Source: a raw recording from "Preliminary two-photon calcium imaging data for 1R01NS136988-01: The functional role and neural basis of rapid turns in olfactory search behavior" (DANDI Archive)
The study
The authors image GLNO neurons, which relay self-motion information through the paired noduli of the fly central complex to the heading (EPG, compass) neurons. Tethered flying flies receive mechanical or visual stimulation simulating rotation at different speeds, to ask how mechanosensation contributes to estimating self-rotation during rapid flight turns (saccades).

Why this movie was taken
It is one of many recordings across flies and stimulus types; this is a visual yaw motion session in a 3-day-old female (sub-32; UAS-GCaMP7f; UAS-tdTomato x R76E11-Gal4). Left panel: GCaMP7f, brighter with calcium. Right panel: tdTomato, an activity-independent reference, same field. The file's channel labels appear swapped, so this assignment is inferred. The two noduli lie one above the other; which is the fly's left is not stated, and the picture may be rotated or mirrored. The clip is a 59.67 s excerpt (raw frames 1827-2768 of 3104), 157 frames about 0.38 s apart, each averaging 6 raw frames, background-subtracted and smoothed. Contrast is fixed but differs between panels. No motion or bleaching correction was made. Scale, stimulus times and wing movements are not given. The clip was not chosen for its content and may be uneventful.

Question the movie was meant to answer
Does GCaMP signal in the two noduli change over time during visual yaw motion, do the two sides change alike or differently, and does the reference channel change too?

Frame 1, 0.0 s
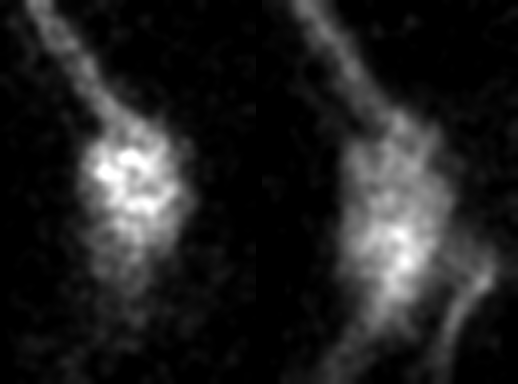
GLNO neurons are thought to carry self-rotation information into the paired noduli. Anatomy from this same driver line gives each cell spiny input arbors in the gall and lateral accessory lobe and boutons in the dorsal nodulus of its own side (PMC6283239). The hemibrain connectome counts only four of them and shows them contacting PEN neurons (PMC9477501), which are excited by turns of one direction and shift the EPG compass bump (PMC5440168). The difference between the two sides could therefore encode turn direction. Visual yaw motion tests how well optic flow alone drives this pathway, while the companion mechanical sessions probe mechanosensation.

At this moment the two sides are unequally active. The upper nodulus holds much more calcium, with GCaMP7f concentrated in bright patches that are probably clusters of swollen axon terminals, while the lower nodulus is faint. Uneven expression or focus does not easily explain this, because tdTomato fills both noduli and is, if anything, stronger toward the lower one. The neurites support the same reading: the process entering the upper nodulus shows in both channels, but the lower nodulus's process is clear only with tdTomato.

The upper GLNO neurons therefore probably fire more, or are less inhibited, than the lower ones, although unequal GCaMP expression remains possible. One frame cannot tell whether this is a steady bias or a response to rotation; with stimulus timing unknown, a later reversal between sides would be the stronger evidence.

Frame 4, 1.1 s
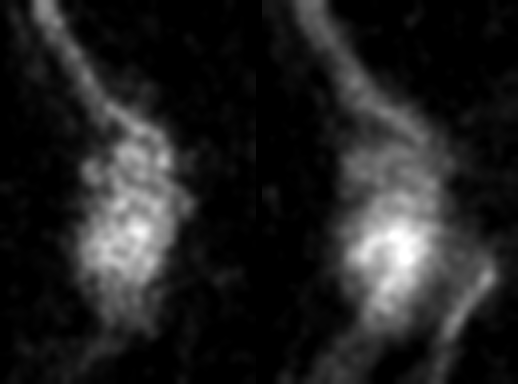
The two GLNO populations have swapped dominance: calcium has fallen in the upper nodulus and risen in the lower one. The upper terminals were still strongly loaded at 0.4 s; by 0.8 s both sides were active together, and now the lower nodulus is the brighter, with its process just becoming visible in GCaMP7f. Fixed unequal expression therefore cannot explain the earlier asymmetry. The overlap probably includes slow calcium clearance and GCaMP7f decay on the upper side, so the underlying firing may have switched faster.

Opposite changes fit a push-pull rotation signal to PEN neurons, probably triggered by a change in visual motion or the fly's own turning, though neither is recorded here.

One caution is that tdTomato also shifts toward the lower nodulus. Since 0.4 s it has fallen by about a fifth in the upper nodulus and risen by about a seventh in the lower, while GCaMP7f fell by about two fifths and rose about 2.6-fold. Focus loss or movement would change both channels in proportion, so the reference change is probably mostly GCaMP bleed-through, and a real activity switch is the better reading on both sides.

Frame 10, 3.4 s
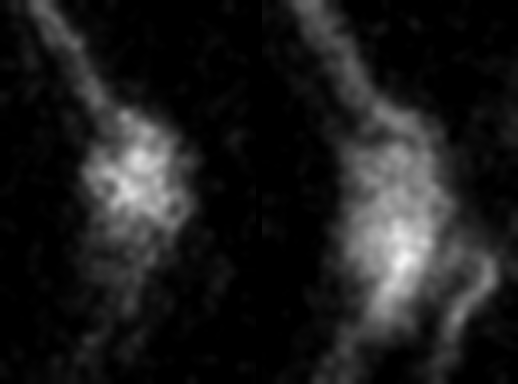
The GLNO populations have switched back, with calcium again dominating in the upper nodulus. Both sides first lost calcium: by 1.5 s the noduli were dim together, with the lower one still slightly ahead. The upper terminals then loaded within one sample, by 1.9 s, as the lower ones went on emptying, and stayed dominant through 2.7 s. That lead narrowed around 3.1 s through upper loss before the lower nodulus dimmed again, leaving the upper one clearly ahead now.

This second reversal makes a steady bias unlikely and suggests a drive that fluctuates on a roughly one-second scale. Changing visual motion or the fly's own steering could each produce it, but neither can be identified here.

From 1.1 to 2.3 s tdTomato rose by less than a fifth in the upper nodulus and fell by about an eighth in the lower, while GCaMP7f gained and lost nearly half. Those small reference changes again share the sign of the calcium changes, as bleed-through would produce, and a focus shift could not account for the larger GCaMP7f swing. This strengthens the case for a real activity switch.

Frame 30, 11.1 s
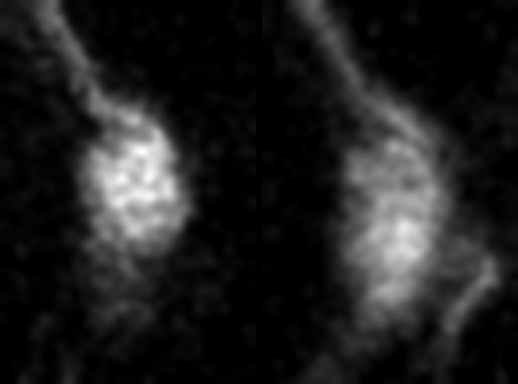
The GLNO populations show a second mode here: both sides can be active or quiet together as well as trade places. The upper terminals loaded further by 4.2 s while the lower stayed faint, then upper loss and lower gain brought the two to balance at 5.0 s. Both then emptied to a shared low near 6.1 s, the upper still ahead. The upper terminals flared for one sample at 6.5 s, the lower ones led from 6.9 to 7.3 s, and the upper reloaded within one sample by 7.7 s and has led since. From 9.2 to 10.7 s the lower terminals held moderate calcium beside that strong upper load, and only now have they dimmed again.

Opposed inputs alone would not produce the shared dip or 1.5 s of joint loading. Probably a common drive, such as flight state or motion strength, sets overall activity, while turn direction sets the imbalance. A pause in the visual motion could also silence both.

tdTomato in the upper nodulus falls and rises with GCaMP7f, but by about a fifth where calcium signal changes by two fifths or more, so bleed-through is likely and loss of focus is not the main cause of the dip.

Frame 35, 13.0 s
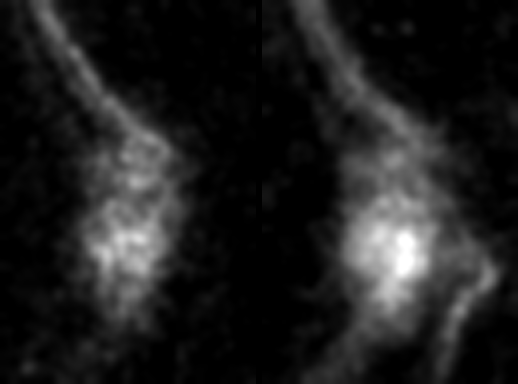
The GLNO populations have traded places again, ending an upper-side lead of about five seconds. GCaMP7f clears in well under that time, so holding the upper terminals loaded through 12.2 s must have needed continued firing, while the lower side stayed almost silent since 11.5 s. By 12.6 s the upper nodulus was losing calcium as the lower one gained it, and now the lower leads, though well below the upper's peak. The drive can therefore hold one sign for seconds, longer than the one-second scale I suggested earlier, and then flip within about 0.8 s. A sustained turn or visual rotation that then reversed would probably produce this.

tdTomato also brightens in the lower nodulus and weakens in the upper, each by about a fifth, while GCaMP7f more than doubles below and halves above. A reference that follows each side's calcium in the same direction, only more weakly, is what bleed-through predicts, and the upper process remains visible. A real reversal is therefore the better reading.

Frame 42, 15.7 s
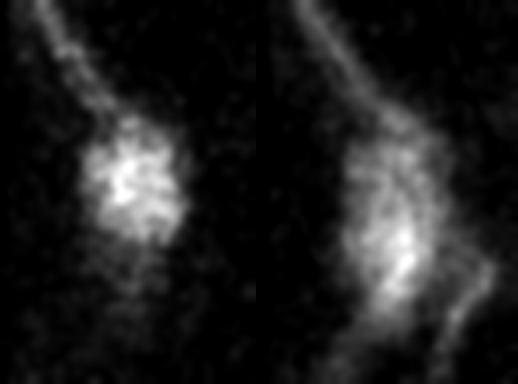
The GLNO populations held the lower-side lead for about two seconds, then flipped it. From 13.0 to 14.9 s the lower terminals kept a moderate calcium level. GCaMP7f would probably have faded over that time after a brief burst, so they likely kept firing. Seconds-long drive is therefore not unique to the upper side, although the lower plateau stays well below the upper peak. That gap could reflect weaker drive, lower GCaMP expression or focus.

By 15.3 s the lower terminals were losing calcium while the upper ones had already begun to gain it, leaving both noduli dim and nearly even. By 15.7 s the upper ones were strongly loaded and the lower nearly empty. Withdrawal on one side and recruitment on the other therefore overlap in this switch, as push-pull drive would produce when rotation slows and reverses.

tdTomato also rises in the upper nodulus, probably through bleed-through, but in the lower it hardly changes from 15.3 to 15.7 s while GCaMP7f there falls by about two fifths. Movement or focus loss would have dimmed both, so the lower-side loss is probably real.

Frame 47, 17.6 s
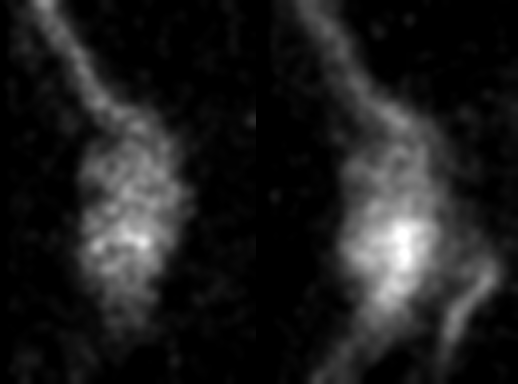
The GLNO populations are handing over again, this time gradually and with both sides active. The upper terminals stayed heavily loaded until about 16.4 s, while the lower ones were almost empty. From 16.8 s the upper side lost calcium as the lower gained it, and now both noduli hold moderate levels, with the brightest patches in the lower one. Drive probably shifted over about a second, as it might if rotation slowed before reversing, rather than flipping abruptly.

Loss on one side and gain on the other have overlapped in most switches here, including those at 0.8, 12.6 and 15.3 s; only near 1.5 s did both sides fall before the upper reloaded. Slow GCaMP7f decay from the higher upper peak probably explains part of the overlap, so firing may overlap less.

tdTomato again shifts toward the lower nodulus. Its repeated, proportionally weaker tracking of each side's calcium points to bleed-through rather than movement, and both processes remain visible in tdTomato.

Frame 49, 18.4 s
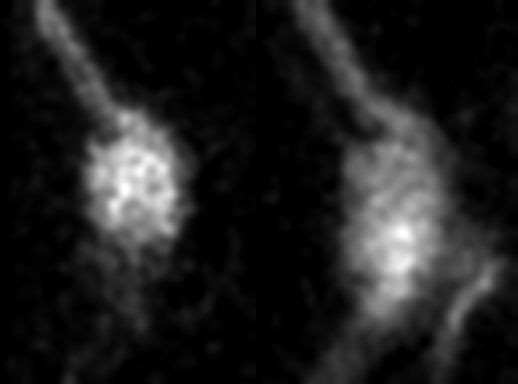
The upper GLNO population has regained its lead, so the handover I described at 17.6 s never became a sustained lower-side lead. By 18.0 s the upper terminals were strongly loaded and the lower ones had dimmed. At 18.4 s the upper side stays loaded while the lower is almost empty. The drive probably weakened or briefly reversed, then returned to its former sign, as it might during a short counter-turn or a pause in rotation.

The lower terminals lost most of their signal within one 0.4 s sample, so GCaMP7f can clear quickly here. Slow decay therefore explains less of the gradual overlap from 16.8 to 17.6 s, and both sides probably fired together then. Unlike at 1.5 and 15.3 s, no dim stage is resolved before the upper side loads.

From 17.6 to 18.0 s lower tdTomato hardly changed while GCaMP7f there fell by more than a third, so focus or movement cannot easily explain the loss. Upper tdTomato rose by about a fifth as GCaMP7f rose by about seven tenths, a gain that bleed-through would give.

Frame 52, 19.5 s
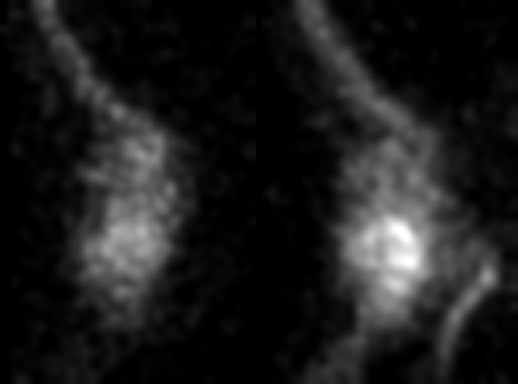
The GLNO populations have handed over to a modest lower-side lead, so the upper side's regained dominance lasted only about a second. The upper terminals began losing calcium first: at 18.7 s they had dimmed while the lower ones were still almost empty. The lower terminals then loaded within one sample, bringing both noduli to similar moderate levels at 19.1 s, and by 19.5 s the upper side had fallen further while the lower kept its signal.

An upper-to-lower switch can therefore start with withdrawal on the losing side before the two overlap. A turn that slows and then reverses could produce that order, as could release of the lower side from inhibition by a shared upstream circuit, though neither can be tested here.

tdTomato changed little as the upper GCaMP7f first fell, which supports a real loss of activity. It shifts toward the lower nodulus from 19.1 s in step with the calcium, probably through bleed-through, which would alter the reference without inflating the GCaMP7f imbalance.

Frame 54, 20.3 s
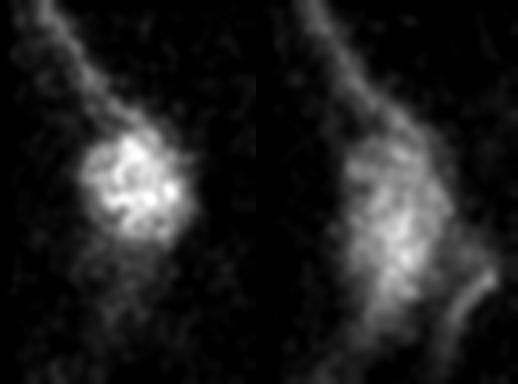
The upper GLNO population has retaken the lead, so the lower side's modest advantage at 19.5 s lasted less than a second. By 19.9 s calcium was already rising in the upper terminals and falling in the lower ones, and now the upper terminals are strongly loaded while the lower nodulus is nearly empty. As at 18.0 s, no dim stage is resolved, so withdrawal before recruitment is not a general rule; gain and loss can coincide, as push-pull drive would produce.

Since about 17.6 s the lower side has gained ground twice, roughly two seconds apart, each time followed by strong upper loading. An oscillating visual stimulus or alternating steering could cause this, but two cycles cannot establish a rhythm.

From 19.5 s to now upper GCaMP7f more than doubled and the lower halved, while tdTomato rose by about a third and fell by about a seventh. The reference follows stepwise and in the same direction on each side, as bleed-through would, so it does not undercut the switch.

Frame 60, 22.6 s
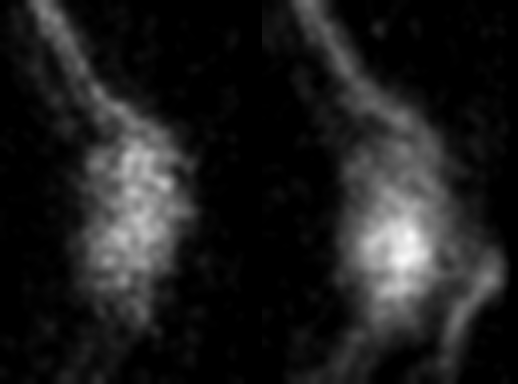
The GLNO populations have moved from strong upper-side dominance to near balance, in a gradual handover that is not yet a clear lower-side lead. The upper terminals stayed heavily loaded through 21.4 s, with the lower ones almost empty, so the upper drive lasted at least a second. By 21.8 s calcium was falling in the upper nodulus as it rose in the lower, and the upper kept declining until both now hold similar, moderate levels.

Loss and gain began within the same sample, unlike at 18.7 s, so the order of withdrawal and recruitment varies in this direction too. A turn or visual rotation slowing toward reversal would probably produce this graded exchange. Lower-side gains now began near 16.8, 19.1 and 21.8 s, which makes repeated alternation more plausible but not strictly periodic.

Lower GCaMP7f more than doubled since 21.4 s while tdTomato there rose only slightly, so the lower gain is well supported. Upper tdTomato has fallen by about a quarter, further than at a similar upper calcium level at 1.1 s, so some focus loss or movement may exaggerate the upper decline.

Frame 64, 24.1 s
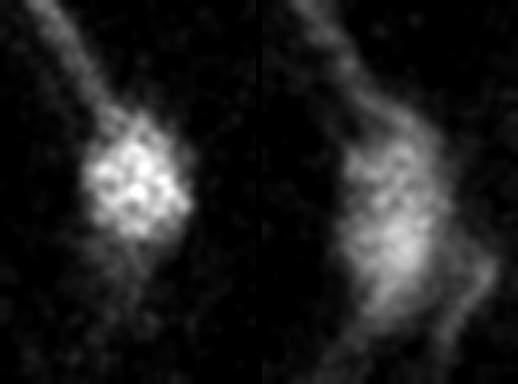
The upper GLNO population has retaken clear dominance, so the handover under way at 22.6 s stopped at balance and the lower side never clearly led. The upper terminals were strongly loaded by 23.3 s, but the lower ones kept weaker, declining calcium through 23.7 s and became nearly empty only at 24.1 s. Recruitment on the upper side therefore ran ahead of full withdrawal on the lower, an overlap not resolved in the quicker switches at 15.7, 18.0 and 20.3 s.

A turn or visual rotation that slowed and then resumed in its original direction would probably produce this. Residual GCaMP7f decay may add to the overlap, but the lower signal has cleared faster before, so some continued firing there is likely. Strong upper loading now returns about three seconds after the last return, against about two before, which argues against a strict rhythm.

From 23.3 s to now lower GCaMP7f halved while tdTomato there fell by only about an eighth, in the same direction. That is probably mostly bleed-through, so the lower-side loss looks real.

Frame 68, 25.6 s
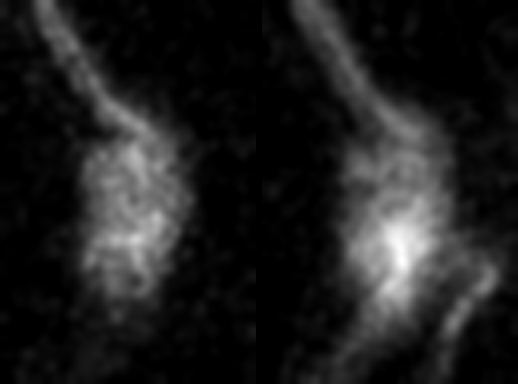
The GLNO populations are handing over again, from strong upper-side dominance to near balance, with moderate calcium on both sides. The upper terminals stayed heavily loaded through 24.9 s, so this bout of firing probably lasted at least 1.5 s. By 25.2 s they had begun to dim while the lower nodulus was still faint; the lower terminals then loaded within one sample as the upper ones fell further.

Withdrawal before recruitment matches the 18.7 s handover, and could reflect a turn or visual rotation slowing before it reverses, or release of the lower side from inhibition. Lower-side gains have now begun roughly 2.3, 2.7 and 3.5 s apart, so the alternation recurs without a fixed period.

tdTomato shifts toward the lower nodulus from 25.2 s by less than a fifth on each side, while GCaMP7f more than doubles below and loses two fifths above; bleed-through accounts for most of that. The upper process also stays clear in both channels while its terminals lose GCaMP7f signal, so the upper side has not simply left focus.

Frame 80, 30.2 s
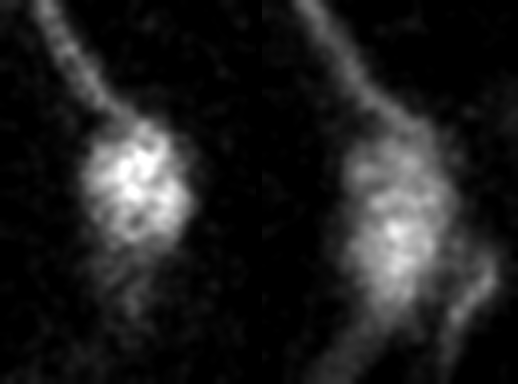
The upper GLNO population has regained dominance, but only after a lower-side lead and two further lapses. At 26.0 s the upper terminals had faded and the lower were clearly ahead, for about one sample; by 26.4 s the two were again nearly even. The upper terminals loaded strongly by 26.8 s and stayed so at 27.2 s while the lower dimmed only partly, then fell to balance at 27.5 s. By 28.7 s the lower terminals were almost empty with the upper loaded. The lower side came back toward balance once more at 29.8 s, and the upper is strongly loaded now.

The lapse at 27.5 s was mainly an upper-side loss, with little lower-side gain, so the two sides need not always exchange activity equally. A drive that favours one direction but briefly weakens or reverses would probably produce this, as might a turn or visual rotation that slows and resumes. Continued upper firing between lapses is likely, because GCaMP7f has cleared faster here.

tdTomato follows each side's GCaMP7f weakly and in the same direction, as bleed-through would, so it does not argue against these exchanges.

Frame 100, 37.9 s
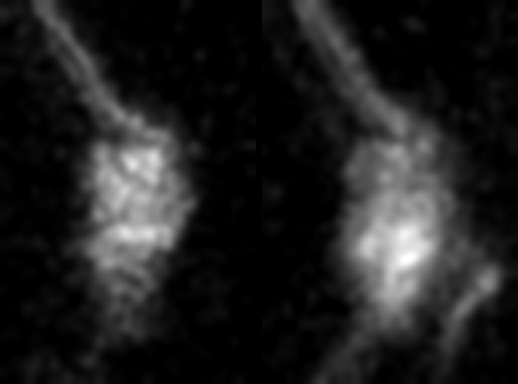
The upper GLNO population keeps its advantage through this interval, and the lower side gains calcium repeatedly without ever clearly leading. The upper terminals dimmed toward the lower ones near 31.0 s and less at 32.1 s, then stayed strongly loaded from 32.9 to 36.3 s, with the lower nodulus nearly empty at first. Now both sides hold moderate calcium, the upper ahead.

The exchange is not strictly reciprocal. From 34.8 to 35.6 s the lower terminals nearly doubled their signal while the upper lost almost nothing, and from 36.7 to 37.1 s the upper ones dimmed although the lower were faint again. Partly independent inputs to each side, or a shared drive added to a turn signal, could produce this; joint loading for three successive samples is too long to be only decay from a switch.

Lower tdTomato rose by well under a tenth from 34.4 to 35.2 s as GCaMP7f there rose by about four fifths, so that gain is well supported. At 36.7 s tdTomato dipped by about a tenth in both noduli, so slight focus loss may add to the upper-side dimming.

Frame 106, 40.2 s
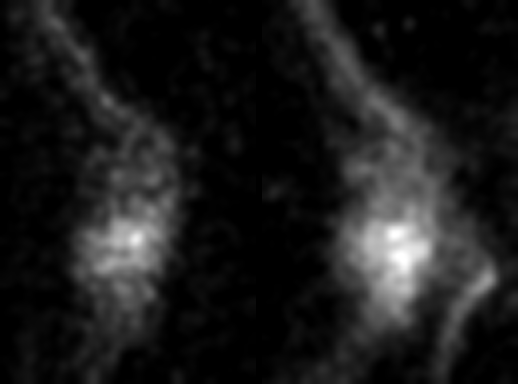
The GLNO populations reach a clear lower-side lead, mainly because the upper terminals gradually lose calcium while the lower ones hold theirs. The two sides were near balance at 38.3 s. The lower nodulus was ahead by 39.0 s, and the upper one kept fading until it was faint at 39.8 and 40.2 s, with no matching gain below.

GCaMP7f has cleared here within a sample or two, so a decline lasting about two seconds probably reflects firing that wanes gradually rather than indicator decay alone. A slowing turn or visual rotation, or fading excitation to the upper side, could produce it. Continued lower firing is likely, since that signal has outlasted its quicker losses.

Lower tdTomato stays steady, but upper tdTomato falls by nearly a quarter while GCaMP7f there falls by more than half. Bleed-through accounts for a reference loss of that size. The upper process also fades in GCaMP7f but stays clear in tdTomato, so focus loss is an unlikely main cause.

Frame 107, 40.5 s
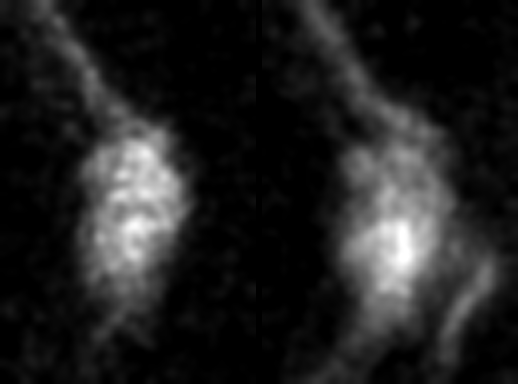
The upper GLNO terminals have reloaded within a single sample, ending the lower side's clear lead, while the lower terminals keep their calcium. Both noduli now hold substantial levels, the upper somewhat ahead, the first strong co-activation since the upper side faded. The upper side took about two seconds to lose its calcium but less than 0.4 s to regain most of it, so its drive probably waned gradually and then returned abruptly, as it might at the onset of a turn or a new bout of visual rotation.

The lower side has not yet withdrawn, so recruitment again runs ahead of withdrawal, as at 23.3 s. Residual GCaMP7f signal could bridge one sample, but a shared drive exciting both sides is also possible; whether the lower terminals now empty would help separate these.

tdTomato rises by about a third in the upper nodulus as GCaMP7f more than doubles, a gain that bleed-through would produce, and it is unchanged in the lower. The upper process also brightens in GCaMP7f without a matching tdTomato gain, supporting real recruitment.

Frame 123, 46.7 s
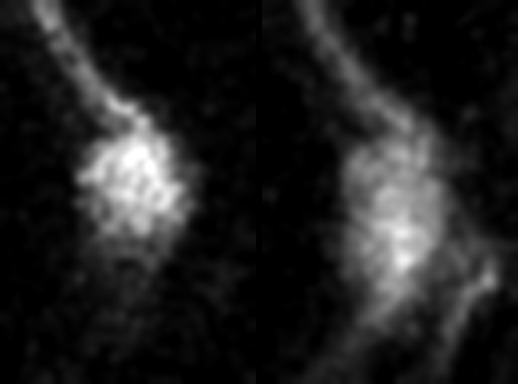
The upper GLNO population regains its dominance and ends strongly loaded, but loses it twice to near balance on the way. The two sides first stayed active together, at almost steady levels, through 41.3 s; the lower terminals had nearly emptied by 41.7 s as the upper gained further. Holding that plateau for about 0.8 s needed continued firing on both sides, so the co-activation at 40.5 s was more than leftover signal, and a brief shared drive is likely.

Around 42.5 to 42.8 s and at 44.8 s both noduli held similar, fairly low calcium, because the upper side lost more than the lower gained. Balance can therefore occur at high total activity, as at 40.5 s, or low. Weakening upper drive with modest lower recruitment, as when a turn or visual rotation slows or briefly reverses, would probably produce these dips; lower GCaMP expression below could also make its gains look small.

tdTomato shifts toward the lower nodulus during both dips, weakly and in step with the calcium, as bleed-through would. The upper process also brightens in GCaMP7f from 44.8 to 46.7 s with proportionally less tdTomato change, supporting real reactivation.

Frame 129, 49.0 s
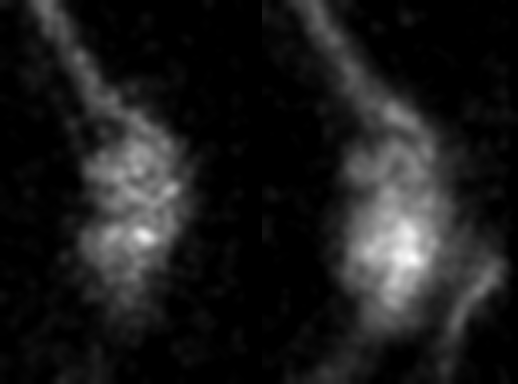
The upper GLNO population holds its dominance for another 1.5 s, then hands over to near balance within about 0.8 s. Its terminals stayed heavily loaded through 48.2 s while the lower ones were almost empty, so upper firing was probably sustained. By 48.6 s calcium was falling in the upper nodulus as it rose in the lower, and now both hold similar, moderate levels. Loss and gain began within the same sample, as at 21.8 s, which fits a push-pull drive weakening or starting to reverse, perhaps as a turn or visual rotation slows.

The brightest lower patch lies close to where tdTomato is also strongest, so it probably marks densely packed terminals rather than one unusually active cluster.

tdTomato falls in the upper nodulus and rises in the lower by about a fifth each from 48.2 s, while GCaMP7f nearly halves above and more than doubles below. Bleed-through of the calcium signal would give that pattern, so both the upper loss and the lower gain are probably real.

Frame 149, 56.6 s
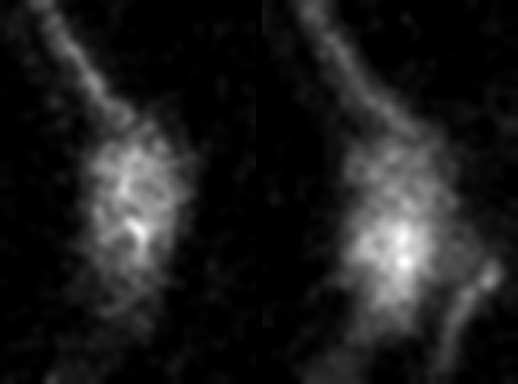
The GLNO populations trade places several times, with one sustained lower-side lead. The lower side was ahead at 49.7 s, but the upper terminals reloaded at 50.5 s for a sample or so. The lower then led from 51.3 to 52.4 s while the upper ones emptied. By 52.8 s both sides held little calcium, the upper already rising, and from 53.6 to 53.9 s the upper terminals were strongly loaded with the lower nearly empty. That dim stage recalls 1.5 and 15.3 s, and fits rotation drive passing through zero before changing sign. The sides moved toward balance at 54.7 s, the upper recovered at 55.5 s, and the lower briefly led at 56.2 s. Now the upper is regaining its lead as the lower falls.

The drive therefore mixes a lower-side bout of about a second with exchanges lasting one or two samples, as brief turns or speed changes might produce.

From 52.0 to 53.9 s upper GCaMP7f more than doubled and lower GCaMP7f fell by about two thirds, while tdTomato changed by about a third and a fifth in the same directions. Bleed-through explains most of that, so the reversal is probably real.

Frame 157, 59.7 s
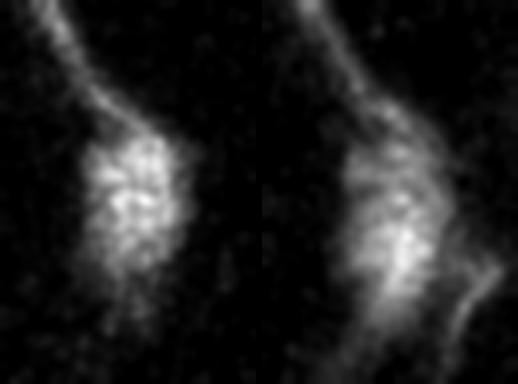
The upper GLNO population regains dominance after a shallow lower-side lead, then begins to lose it as the clip ends. At 57.0 s both sides held little calcium, the lower slightly ahead, and by 57.4 s both had dimmed further. By 57.8 s the upper terminals were strongly loaded and the lower nearly empty, a contrast that lasted through 59.3 s, so upper firing was probably sustained. This again fits rotation drive passing near zero before changing sign. Now the upper side has dimmed modestly and calcium extends into the near part of the lower nodulus, possibly the start of another handover.

Upper tdTomato rose by about three tenths as upper GCaMP7f doubled at 57.8 s, a gain bleed-through would give. It hardly changes at 59.7 s, so focus loss is unlikely to explain the final upper dimming.

Across the clip, the noduli mostly change in opposition, with some shared dips and co-activation. tdTomato follows each side's GCaMP7f weakly, without delay and in the same patches, so the reference changes are probably mostly bleed-through and the switches are credible. Whether vision or steering drives them remains unknown.

